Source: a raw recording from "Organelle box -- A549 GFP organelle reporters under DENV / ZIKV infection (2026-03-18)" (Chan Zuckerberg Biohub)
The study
Live A549 human lung adenocarcinoma cells, each well carrying one GFP-tagged organelle marker, are imaged in 3D every 6 hours on a spinning-disk confocal, with Dengue virus, with Zika virus or uninfected (two replicate wells).

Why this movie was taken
It is one of 17 uninfected fields with this marker (wells A4 and B4; this is B4), a reference for 9 Dengue and 9 Zika fields. No virus was added. Both panels show the same field. Left: GFP-tagged ATG101, a marker for autophagosome formation sites, as a maximum projection that may not span the cells' whole depth; gamma 0.7, fixed contrast, brightest parts can saturate. Right: label-free phase reconstructed from brightfield, one plane. There are only 4 frames, at 0, 6, 12 and 18 h after the first, so cells can move, divide or detach unseen between them. Scale: 0.353 µm per pixel. Bleaching, drift and focus are not corrected. Fields of one well may overlap and are not independent replicates. The field was not chosen for what it shows.

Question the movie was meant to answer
Without virus, how are the ATG101 signal and the cells' number, shape and arrangement at each time point, and does any of this change over 18 h?

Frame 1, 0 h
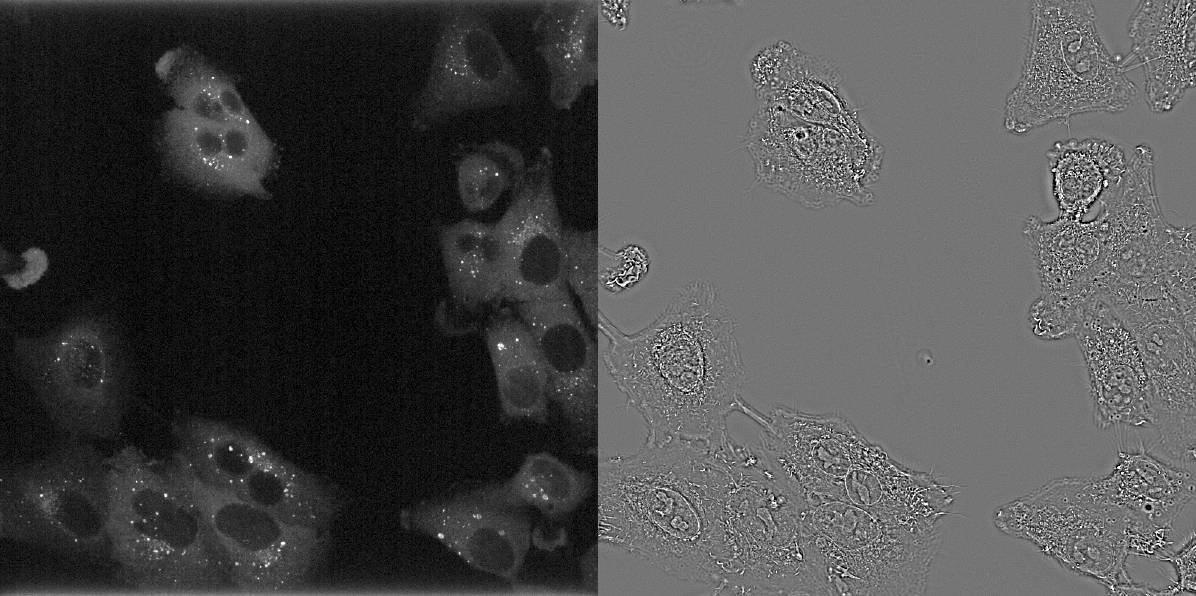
These are A549 cells, an adherent lung adenocarcinoma line, and GFP-ATG101 reports where they may be starting autophagosomes. From other work, ATG101 pairs with ATG13, in a complex with ULK1 and FIP200 (PMC12187132). Active mTORC1 restrains this complex in well-fed cells; when it is engaged, it gathers on ER-associated sites where the isolation membrane begins, usually for minutes. Images six hours apart therefore sample new sets of sites rather than follow individual ones, and puncta counts alone cannot measure autophagic flux. No virus is present, so the field asks how much the marker and the cells vary by themselves.

At 0 h, most ATG101 is diffuse in the cytoplasm and sparser in the nuclei, which appear as dark ovals. Nearly every cell also carries puncta, often clustered beside the nucleus, consistent with basal initiation. The largest, brightest clump, about 2.5 µm across in a cell of the right-hand island, could instead be aggregated tag or autofluorescent lysosomes. Cells differ in both diffuse level and puncta number.

The culture is sparse: roughly 15 to 20 cells sit in islands around a wide bare area, and cells cover about half of the field. Most are spread, with thin margins and visible nucleoli. One compact, blebbed cell above the right-hand island, still bridged to the cell below it, is less attached, perhaps finishing division, respreading or dying; one frame cannot say. A dense crescent at the left edge has even diffuse ATG101 but no nucleus or puncta, so it is probably the thick, ruffling front of a cell lying outside the field rather than a rounded cell.

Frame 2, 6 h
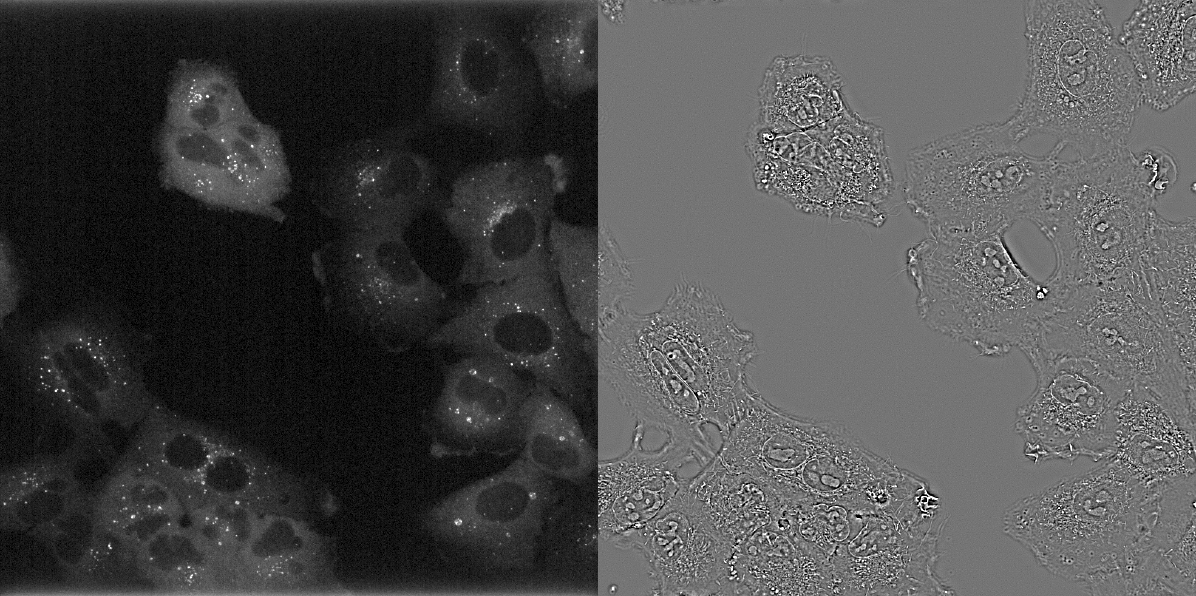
Over these six hours the right-hand island expands by spreading and migration. Two flat cells now occupy ground that was bare, one trailing a gap between itself and its neighbours. Their diffuse ATG101 is dim, probably because thin cytoplasm contributes less signal, not because they have lost the protein. The compact cell is no longer at its old place; it may have respread as one of them, and the cell it was bridged to may be the other, though the six-hour interval hides this. At the left edge the dense crescent has given way to a flat margin, so the cell there has probably exchanged a thick ruffle for a thin, spread front.

The lower-left island gains nuclei. The cell at its upper left, which had one nucleus at 0 h, now has two slender nuclei lying side by side with puncta along their outer flanks, and smaller, closer cells lie below. Both suggest division, but no mitosis was caught.

Puncta persist in most cells, mainly beside nuclei. One right-island cell now packs them into a tight juxtanuclear crescent; probably the same cell had a looser cloud there at 0 h, which may reflect clustering of membranes in that region. Others have ring-shaped spots 2 to 3 µm across, suggesting tag around vesicles, possibly autophagic or lysosomal. The upper cluster stays compact, with brighter diffuse signal, from thickness or expression.

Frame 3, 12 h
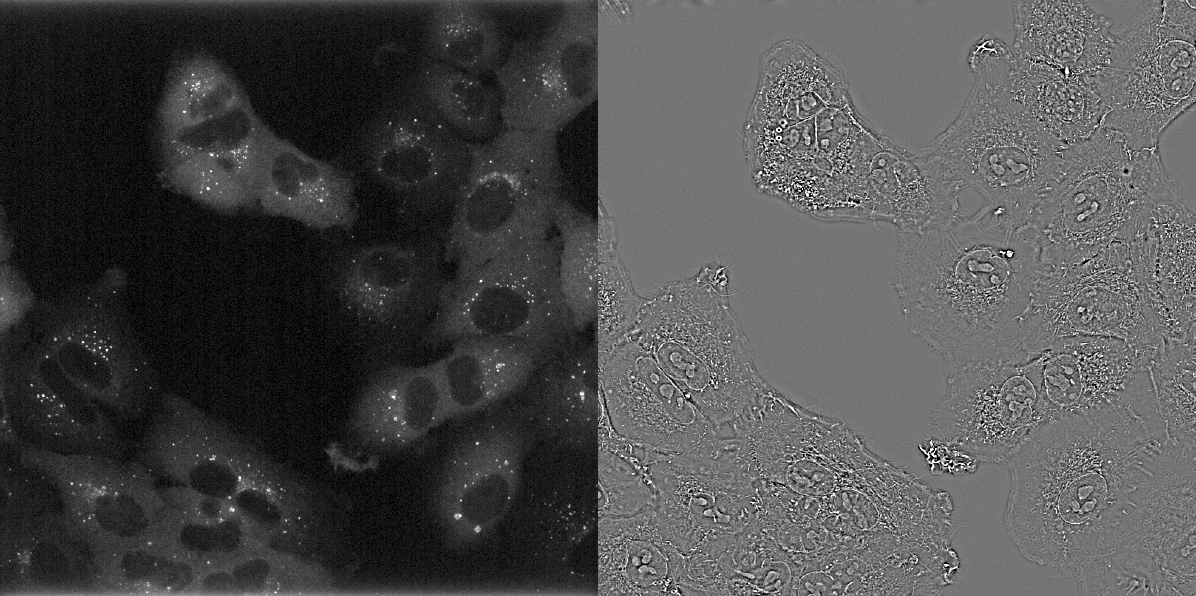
The uninfected cells keep closing the bare area, now about 30% of the field, and the islands are beginning to join. The upper cluster, compact until now, has sent a cell with strong diffuse ATG101 toward the right-hand island, where it meets a thin, dim cell. The hole beside the lower flat cell has closed, probably by lamellipodial spreading; a smaller opening remains where the two flat cells meet the upper cluster.

At the top of the right-hand island, two smaller, granular cells now lie where one large cell was, with a compact dense spot on their shared border that may be a midbody, so division is likely. In the lower-left island a dark seam now runs between the two nuclei that lay side by side at 6 h, and puncta lie on their opposite outer sides; they are probably separating sister cells. In the lower right-hand island, two adjoining cells share similar diffuse signal and a similar arrangement of puncta, but a neighbour's migration could also explain that pair. No mitosis was caught.

ATG101 puncta show no field-wide rise or loss: their number per cell-covered area is close to that at 6 h. The juxtanuclear crescent persists as a looser cap around the nucleus. If this is the same cell, its position probably follows a stable membrane region such as the Golgi or pericentrosomal area, even as individual sites turn over.

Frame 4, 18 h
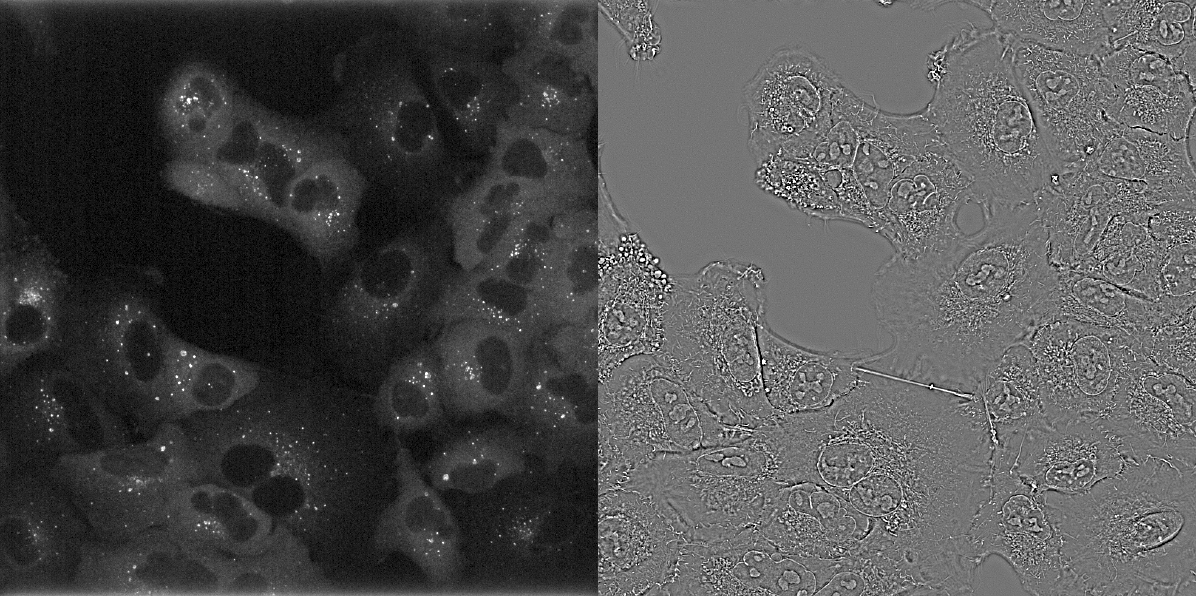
The two islands have now joined across the lower gap, and cells cover about 80% of the field, leaving bare ground mainly in the upper left and centre. Much of the closing is by one very flat cell at the edge of the lower-left island, probably spreading by lamellipodia. It appears to hold two nuclei, paired in the same way in every frame since 0 h and with no border between them, so it is probably binucleate, perhaps from an earlier failed cytokinesis. Its diffuse ATG101 is dim, as expected for thin cytoplasm, while puncta still cluster beside the notch between the nuclei, again suggesting a stable membrane region. The lower-left nuclei that were separated by a seam at 12 h now lie well apart, supporting completed division there.

The ruffle-like patch facing the lower gap at 12 h is gone, and the right-hand cell behind it is more compact, perhaps having retracted on contact. A straight strand about 40 µm long near the new junction could be a taut cell edge or retraction fibre.

Roughly 30 or slightly more cells are now present, against 15 to 20 at 0 h. Entry from outside contributes as well as likely division: the cell whose margin lay at the left edge has moved in far enough to show its nucleus, a dense cap of puncta and a border of refractile beads, which could be blebs or vesicles. Puncta size and number still vary between cells, some remaining ring-shaped, without a clear field-wide trend over 18 h.

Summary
GFP-ATG101 reports part of the ULK1 initiation complex. From other work, mTORC1 restrains this complex in fed cells, and it gathers briefly where autophagosomes begin. Throughout the movie these uninfected A549 cells keep most ATG101 diffuse in the cytoplasm, with puncta often beside the nucleus, consistent with basal initiation; some puncta could be aggregates or lysosomes.

The larger change is in the culture. Cells cover about half of the field at 0 h and about 60, 70 and 80% at 6, 12 and 18 h. By 6 h flat cells enter the bare area from the right-hand island, and by 12 h the upper cluster meets them. By 18 h the lower islands have joined, leaving bare ground mainly at the upper left and centre. Spreading and migration probably closed most of it. Division probably contributed: in the lower-left island one nucleus is followed by two, then a seam between them, then two separated nuclei; at the top of the right-hand island one large cell is followed by two smaller ones with a possible midbody. No mitosis was caught. Very flat cells look dim, probably because they are thin, while the upper cluster stays brighter through thickness, expression or both.

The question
The movie answers this partly. All four frames show diffuse ATG101 with puncta in most cells, varying from cell to cell. Detected puncta per cell-covered area stay at about 10 to 12 per 1000 µm², and typical diffuse signal shows no steady rise or loss. Other uninfected fields vary more: one from the same well was similarly steady, but in two from the other well puncta density fell by roughly a third as cells crowded, so one field does not define the baseline. Cell number rises from roughly 15 to 20 at 0 h to about 30 or slightly more at 18 h; overlap and binucleate cells make these approximate. Both division and entry probably add cells, since one cell is seen moving in at the left edge, but their shares cannot be separated. Cells remain mostly spread and attached, changing from separate islands to a largely joined sheet; the 0 and 18 h frames show this best. Widespread death is not seen, though the fate of one compact cell is unknown. Six-hour gaps, projection depth and uncorrected bleaching prevent conclusions about initiation rate, flux or small intensity changes.

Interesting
1. One lower-left cell is probably binucleate. The same nuclear pair, without a border between, is visible at 0, 6, 12 and 18 h. It could reflect failed cytokinesis; confidence that it is binucleate is moderate to high, that cytokinesis failed is low. A membrane label, DNA stain and imaging every few minutes would separate this from overlapping cells.

2. A juxtanuclear cloud of puncta at 0 h is a tight crescent at 6 h and a looser cap at 12 h, probably in the same cell, which cannot be followed confidently to 18 h. Initiation may favour a stable ER, Golgi or pericentrosomal region, or lysosomes may collect there. Confidence is low to moderate. Co-imaging FIP200 or WIPI2 with Golgi and lysosome markers, then depolymerising microtubules, would test it.

3. Some spots are 2 to 3 µm across or ring-shaped, larger than a typical autophagosome. One lower-right cell, probably the same one, carries one or two such bright spots at 6, 12 and 18 h. If they are the same structures, they outlast initiation sites and are more likely lysosomes, autofluorescent bodies or aggregates; confidence is low. Higher-resolution imaging with LC3 and LAMP1, untagged controls, and ULK1 or VPS34 inhibition would help distinguish autophagic structures from lysosomes, autofluorescence or overexpression artefacts.

